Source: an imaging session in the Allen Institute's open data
# A visual cortex neuron that bursts at rest and favours the pauses

Near the top of a mouse's primary visual cortex sits a neuron whose cell body barely responds to the brisk, well-tuned visual input arriving on and around its dendrites. In an hour of gratings and films it produced 42 detectable bursts. Forty came while the mouse sat still. During a repeating sequence of gratings, half began in the brief grey pause, mostly early on. The gratings that delivered the most glutamate, shown at other times, produced none. The clearest advance warning, given before a minority of bursts, came from an apical synapse that responds to a part of the screen about 50° away from where the summed input looks.

This is one cell in one mouse, seen through a few dozen of its thousands of synapses. It suggests how far a neuron's output can depart from its most conspicuous input.

## The cell and the experiment

A pyramidal neuron collects excitation on two sets of branches. Basal dendrites spread around the cell body and are generally thought to receive mostly local and ascending input. Apical dendrites climb towards the surface, where they also meet long-range axons. Theories of predictive processing propose that the cell compares evidence arriving on the first set with context arriving on the second.

The neuron here, presumably a pyramidal cell of upper layer 2/3, belonged to a four-month-old wild-type male. It carried a green glutamate sensor, iGluSnFR4f, which reports transmitter arriving at single synapses (Nature Methods 2025, PMC12904790), and a red calcium sensor, RCaMP3. A fast two-photon microscope followed two planes at once. The apical plane, at a nominal depth of 88 µm, held 18 release sites. The basal plane, at 117 µm, held 10 sites and the cell body. "Summed glutamate" below means the signal from everything imaged in a plane, including synapses too faint to isolate and any labelled neighbours. Signal sizes are percentage changes in fluorescence, and ± values and error bands are standard errors unless stated.

The head-fixed mouse was free to run and had no task. For 28 of the 74 minutes it watched 1,248 repeats of a sequence: gratings drifting at 90°, 45°, 0° and 45°, then grey, each for about a quarter of a second. In 140 repeats the third item was replaced or left out. Other periods showed gratings in 14 directions, alone or in a random stream, then films and small patches for mapping receptive fields. No eye measurements were available, so effects of movement include those of arousal and gaze.

## The neuron bursts rarely, and at rest

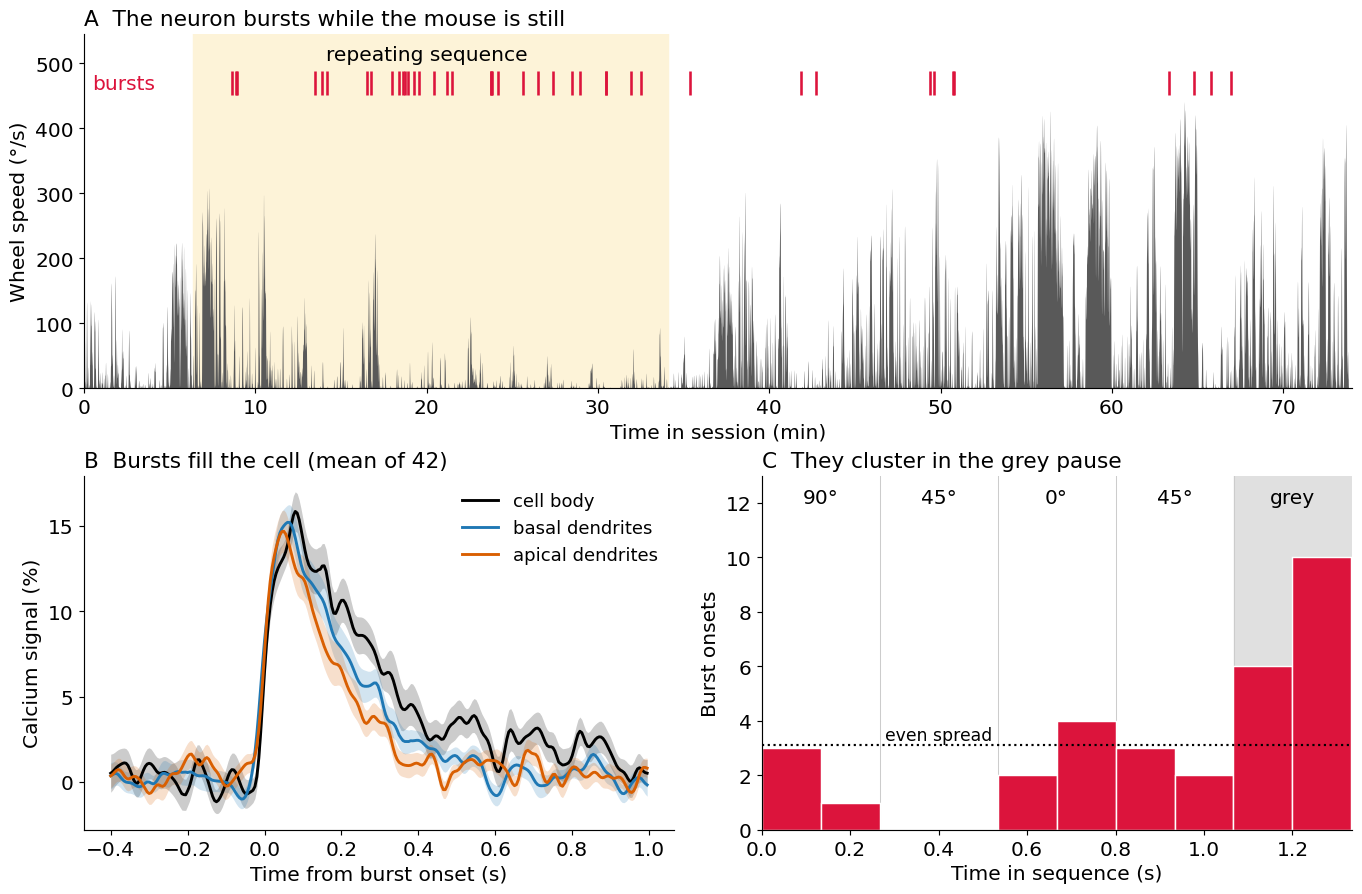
In the 60 minutes when both planes could be followed, calcium rose together in the cell body, basal dendrites and apical dendrites 42 times, or 0.7 times a minute. Chance coincidence would give fewer than one such event. The median rise at the cell body was 13% and the largest 33%. Calcium decayed with time constants of roughly 160 ms in the apical dendrites, 180 ms in the basal dendrites and 220 ms in the cell body, as expected if thin branches clear it faster. These events are probably bursts of action potentials spreading back into the dendrites. Single spikes may well have gone unseen.

The mouse was still for 48% of this time, yet 40 of the 42 bursts fell in stillness. Its long quiet spell in mid-session does not explain this. Random moments within a minute of each burst would have put about 15 of them in movement, against the two observed. Nor did movement hide them: artificial bursts of average size were recovered 98% of the time in running and 99% in stillness.

Sparse firing fits other work, in which the fraction of visually responsive cells nearly doubles from upper layer 2 to layer 4 (eNeuro 2020, PMC7092962). The preference for rest runs against the usual finding that locomotion strengthens pyramidal responses in this area (eLife 2016, PMC5030095). Movement could silence this cell by recruiting inhibition or by withdrawing particular excitatory inputs. Inhibition was not measured, but there is some evidence below for withdrawal.

## Bursts favour the grey pause, mostly at first

Of the 31 bursts during the repeating sequence, 16 began in the grey fifth of the cycle, where about six would be expected (p < 0.001 for locking to the cycle). None began during the second grating. The cell was quietest shortly after the gratings started and most likely to burst about a second later, when they stopped.

This could look like anticipation of the next sequence, but if anything it faded with experience. Eleven of the first 15 bursts fell in the pause, against five of the last 16, a share no longer clearly above chance. The cell also burst a few times on the grey screen between widely spaced gratings, where there was no sequence to anticipate.

A simpler guess is release from suppression. Large stimuli suppress most neurons in mouse visual cortex (Current Biology 2013, PMC3661981), and these gratings filled the screen. Inhibition that is strongest at the first grating, weakens through the rest and lifts at the end would give this timing. It would not explain the silence during running, which weakened suppression in that study. Most pause bursts began more than 130 ms into the grey, so excitation triggered by the gratings' disappearance would also fit.

## One apical synapse, perhaps two, leads some bursts

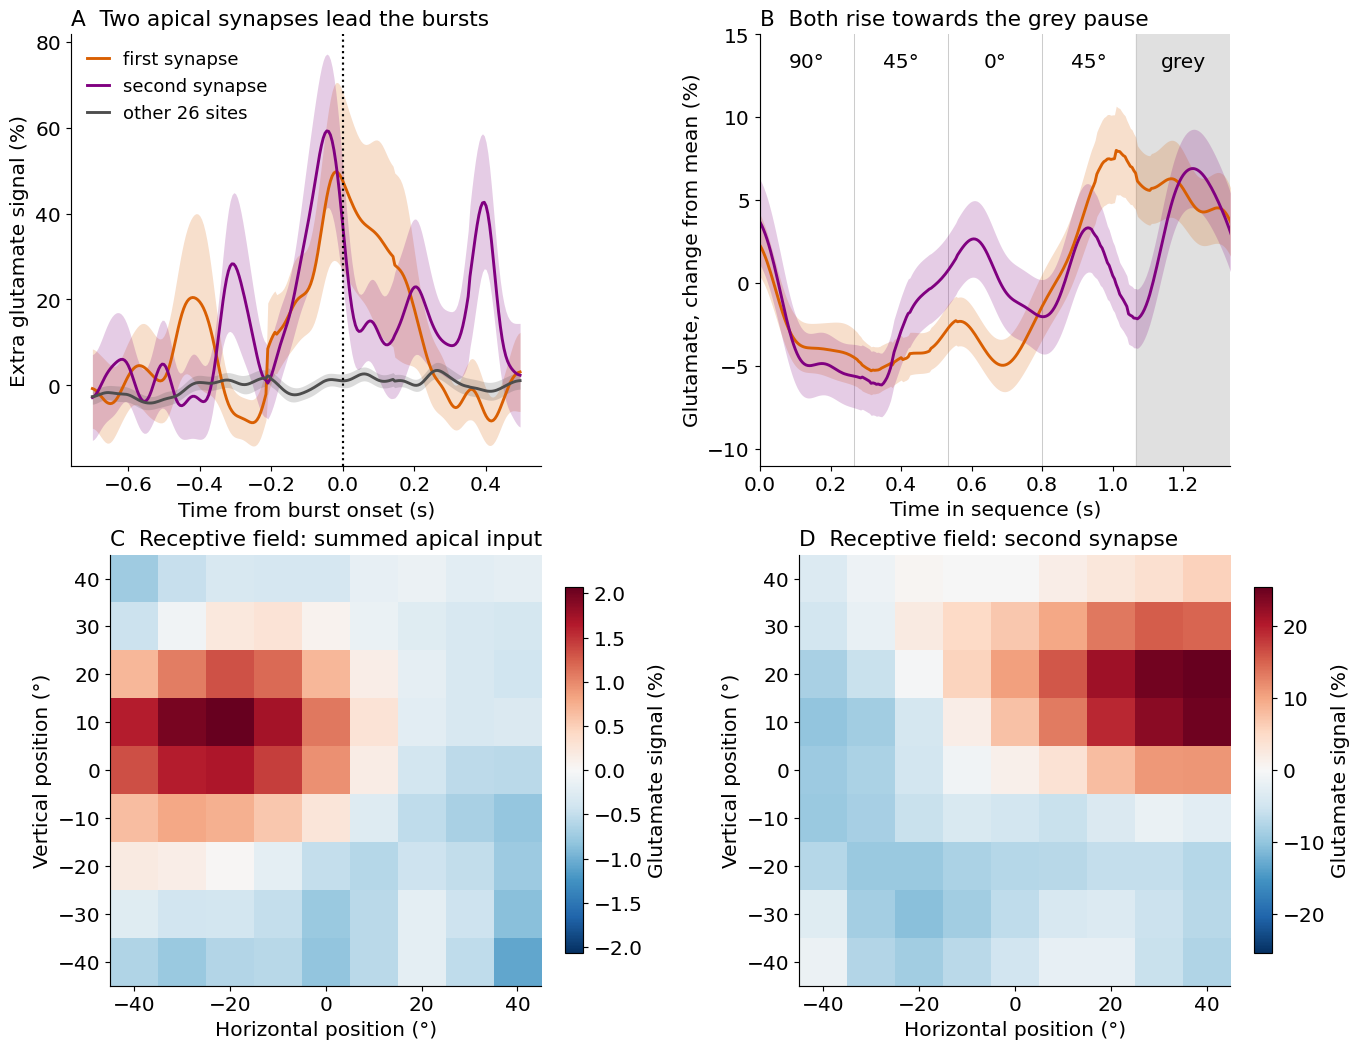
Most synapses did nothing special before a burst. Two stood out. Between 150 and 20 ms before calcium rose, their glutamate signals averaged 30% and 42% above their levels at comparable moments, matched for movement and for position in the sequence. The second synapse's lead is secure (p = 0.0003, allowing for all 28 sites). The first is borderline (p from about 0.01 to 0.1, depending on which faint bursts and comparison moments are counted), and it stayed as high after the burst began. At each, three bursts supplied about half of the average, although both ranked near the top in early and late bursts alike. They lay 143 µm apart on different apical branches, too far to share a puff of glutamate. Summed glutamate changed little beforehand, by 1% or less in each plane.

The two synapses shared the neuron's habits. Each signal was about 7% higher in the grey pause than during the gratings, whereas the summed input fell, although the first had already peaked during the last grating. When the mouse began to move, the first dropped by 14% and the second by about 7%. Large releases at both were three times rarer in movement than in stillness.

The second synapse also looked elsewhere. Small patches drove the summed apical glutamate best at a spot 20° to one side of the screen's centre. This synapse preferred patches 30° or more to the other side, in both halves of the trials. The first synapse leaned towards that same far side, although its map was too weak to trust alone. An input displaced by about 50° is unlikely to come from an adjacent neuron. A long horizontal axon or feedback from another visual area is the natural guess.

The pair was neither necessary nor sufficient. Each synapse was in its top tenth of activity before only 12 of the 42 bursts, where chance predicts four. Of 671 episodes of strong release by the pair, only 20 contained a burst. They may be two visible members of a larger group of inputs that becomes active at rest and sometimes carries the cell over threshold.

## Gratings drive the dendrites but not the cell body

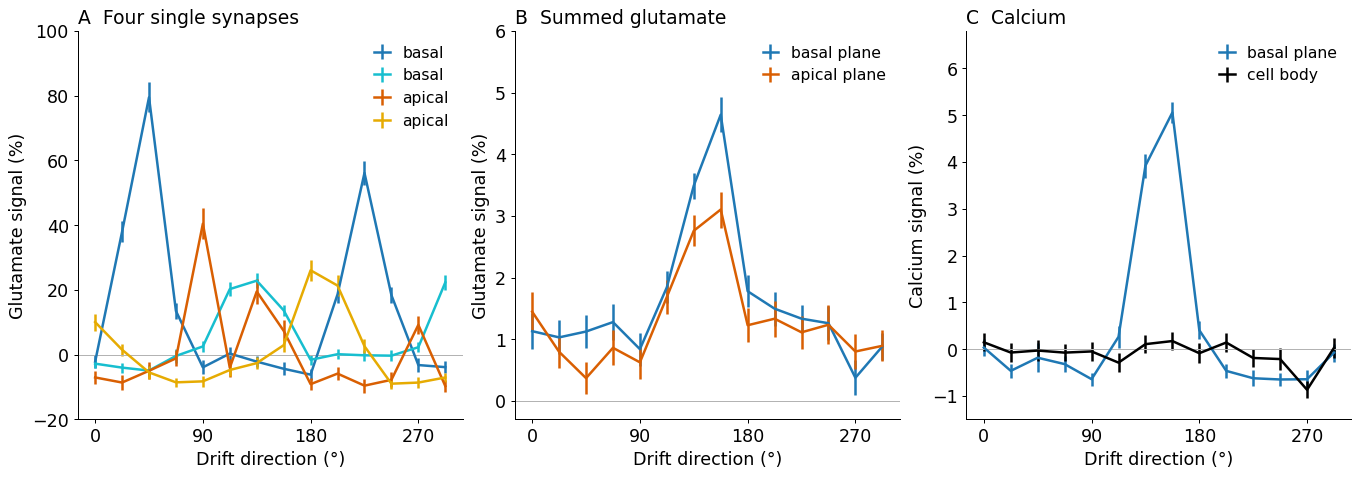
Gratings reached the dendrites quickly. Summed glutamate was halfway to its plateau 75 to 80 ms after onset in both planes. Among the isolated synapses, the basal ones carried most of this drive. Averaged over directions, their signal rose by 6.9%, against 0.5% for apical sites (p = 0.009), several of which were suppressed. Seven of the 10 basal sites and four of the 18 apical sites had direction tuning that held up in a separate set of trials. Two of those basal sites are probably one synapse seen twice.

The tuned synapses disagreed with one another. Their preferred directions ranged from 45° to 292.5°, and the strongest gave an 80% response at 45° and almost nothing at 90°. Such diversity is well known among the inputs to cortical neurons (Frontiers in Synaptic Neuroscience 2022, PMC9360921).

The sum nevertheless had a clear preference. Gratings at 135° and 157.5° raised basal glutamate by 4.0%, against 1.2% for the other directions. The apical figures were 2.9% and 1.0%. The two opposite directions were never shown, so this may be a preference for orientation. The peak held in all three test periods and in both stillness and movement. It probably reflects a bias shared by many faint synapses, since the strongest single synapse contributed nothing to it.

The cell body did not follow. Its calcium changed by 0.1 ± 0.1% for those two directions. None of 234 such presentations evoked a burst, although the mouse was still for 125 of them. A cell this quiet would have produced only about one by chance, so this shows a lack of drive and does not prove suppression. Still, these gratings delivered about four times the extra basal glutamate that preceded a real burst. The total amount of glutamate in the imaged planes is evidently a poor guide to when this cell bursts. Which synapses are active, and how much inhibition comes with them, may matter more.

## Calcium that spares the cell body may belong to neighbours

Something in the basal plane did answer those gratings. Calcium across that plane rose by 4 to 5% at 135° and 157.5°, and by less than 0.5% just one step of 22.5° to either side. The response appeared on 86% of isolated presentations and trailed the glutamate by about 15 ms. It was concentrated on a short stretch of dendrite about 100 µm from the cell body, where the red signal rose by 21 to 35%. It was far more selective than the summed glutamate, as if a threshold had cut away the weaker responses.

It could be a local dendritic spike that fails to fire the cell, since the stretch received glutamate tuned to similar directions. It could equally be a dendrite of another labelled neuron. The stretch was imaged as an island with no visible link to the cell body, and its rise during whole-cell bursts, 5 ± 3%, is too uncertain to establish one.

Two further observations make neighbours a serious possibility. Small patches in the receptive field raised basal-plane calcium by 15%, in a partly different set of places, while the cell body changed by only 1.3%. And over the session the basal plane had about 150 calcium events as large as its bursts, during which the cell body rose by only 2%. Three quarters of these came during movement, when this cell hardly ever burst. Such activity is what ordinary spiking neighbours would give. Some of the glutamate could then belong to neighbours too, which would soften the contrast between this cell's input and its output.

## The inputs register repetition, with little sign of surprise

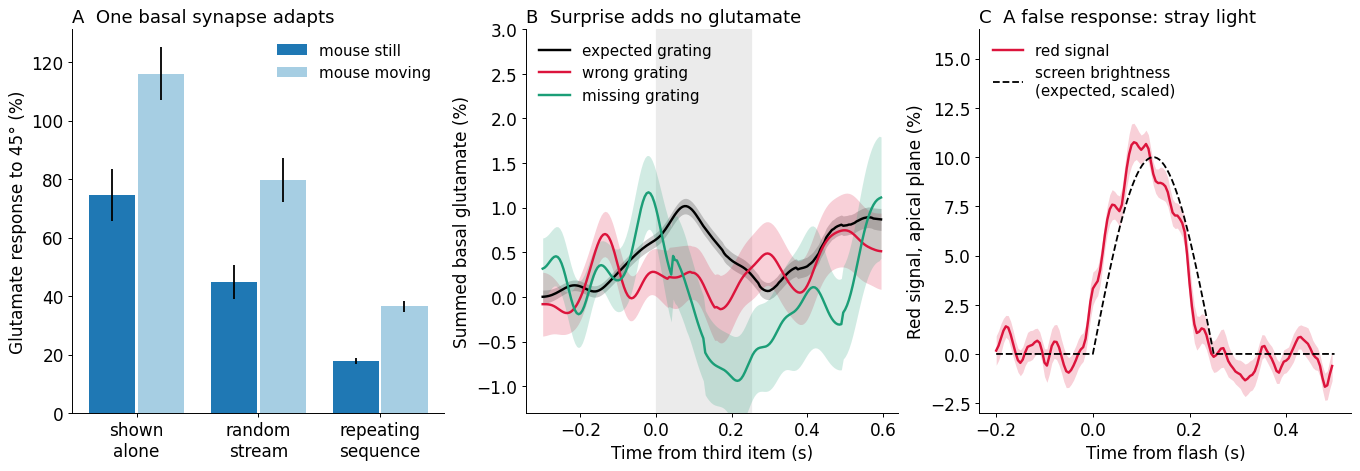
The strongest basal synapse depended heavily on recent history. With the mouse still, its response to a 45° grating was 75% when the grating appeared alone, 45% in a random stream and 18% in the repeating sequence. Movement raised all three values, to 116%, 80% and 36%, and kept their order. Most of the loss came within the first 20 repeats, and the response to isolated gratings had recovered in the period after the sequence. Adaptation of the presynaptic neuron, or depletion of its vesicles, would explain this. It was not universal: another synapse that responded to 45° did so more strongly within the sequence.

History also left a mark on the population. The 45° grating occurs twice per cycle, and the 28 sites together distinguished the two occurrences on 72% of held-out presentations, against 50% by chance. Lingering responses to the preceding grating are enough to account for this.

Breaking the sequence added no detectable glutamate. Relative to the expected grating, a wrong one changed summed glutamate by +0.2% in the apical plane and −0.4% in the basal plane, with 95% margins of about 0.6%. Leaving the grating out altogether lowered it by only about 1%, so a modest surprise signal could have been missed. Individual synapses tended to report what was on the screen. Their pattern of responses to a wrong grating resembled their pattern for the same grating in the random stream, at less than half the size (correlations of 0.56 and 0.78 for the two substitutes, the first owed mostly to one synapse). Only one burst followed a wrong or missing grating within the same cycle.

One basal site did respond about 15% more to an unexpected 45° grating than to an expected one. It gave brief transients at most changes of image, and this substitution abruptly reverses the stripes already on the screen, so a local change in brightness is the likelier cause. A study of layer 2/3 cell bodies likewise found no error response to substituted gratings, though after days of training it found one when a grating was held in place of its successor (Knudstrup and colleagues, 2024 preprint, PMC10849505). Half an hour may be too little, although this mouse's earlier exposure to the sequence is unknown.

The most dramatic apparent surprise response was false. One kind of violation, intended as a halted grating, was in fact a brightening of the whole screen. The apical red signal rose by about 10% with no neural delay and followed the expected brightness, which marks it as stray screen light. These events are not counted among the bursts.

## Synapses act almost independently, and movement divides them

With the average visual response set aside, synapses shared very little. The mean correlation was 0.008 between sites more than 20 µm apart and 0.006 between planes. On a grey screen, distant pairs were just as independent, at 0.004. Only five pairs exceeded 0.2, all less than 5 µm apart, where a shared axon, spreading glutamate and optical overlap cannot be told apart. Unreliable release and measurement noise both pull these numbers down.

The two synapses that rose before bursts correlated at 0.08 during the sequence, among the highest of 337 distant pairs. That link was not detectable in the 68 seconds of still, grey-screen time available. Summed glutamate in the two planes was far more alike, correlating at 0.71 during the sequence and 0.64 on grey. Weak common drive adds up over many synapses, although blood flow and brain motion would contribute too.

Movement did not simply turn the input up. In the first second of a movement, six sites clearly fell, five of them apical, and four rose. Small shifts of focus may contribute to these changes. One apical synapse acted earlier, rising by 8.5 ± 1.3% between 300 and 100 ms before the wheel turned, across 177 starts, or by about 5% when weaker starts were included. The rise was as large in the half of starts with the least brain motion. Its axon may carry a signal of movement preparation or rising arousal, though small fidgets also began around then.

## What the cell suggests

The imaged dendrites carry at least two kinds of excitation. One is prominent on the basal branches, locked to gratings and varied in its tuning. The other, glimpsed at two apical synapses, favours rest and pauses and includes information from a distant part of the visual field. A minority of bursts followed large releases of the second kind, which does not show that those releases caused them.

A plausible account is that full-screen gratings bring enough inhibition to cancel their own excitation, leaving the cell to burst when that inhibition lapses and its apical inputs happen to coincide. That remains a guess. Small patches barely moved the cell body either, but nearly all of those in its input's receptive field came while the mouse was moving. Voltage recordings from such cells at rest, with stimuli of different sizes, would test it.

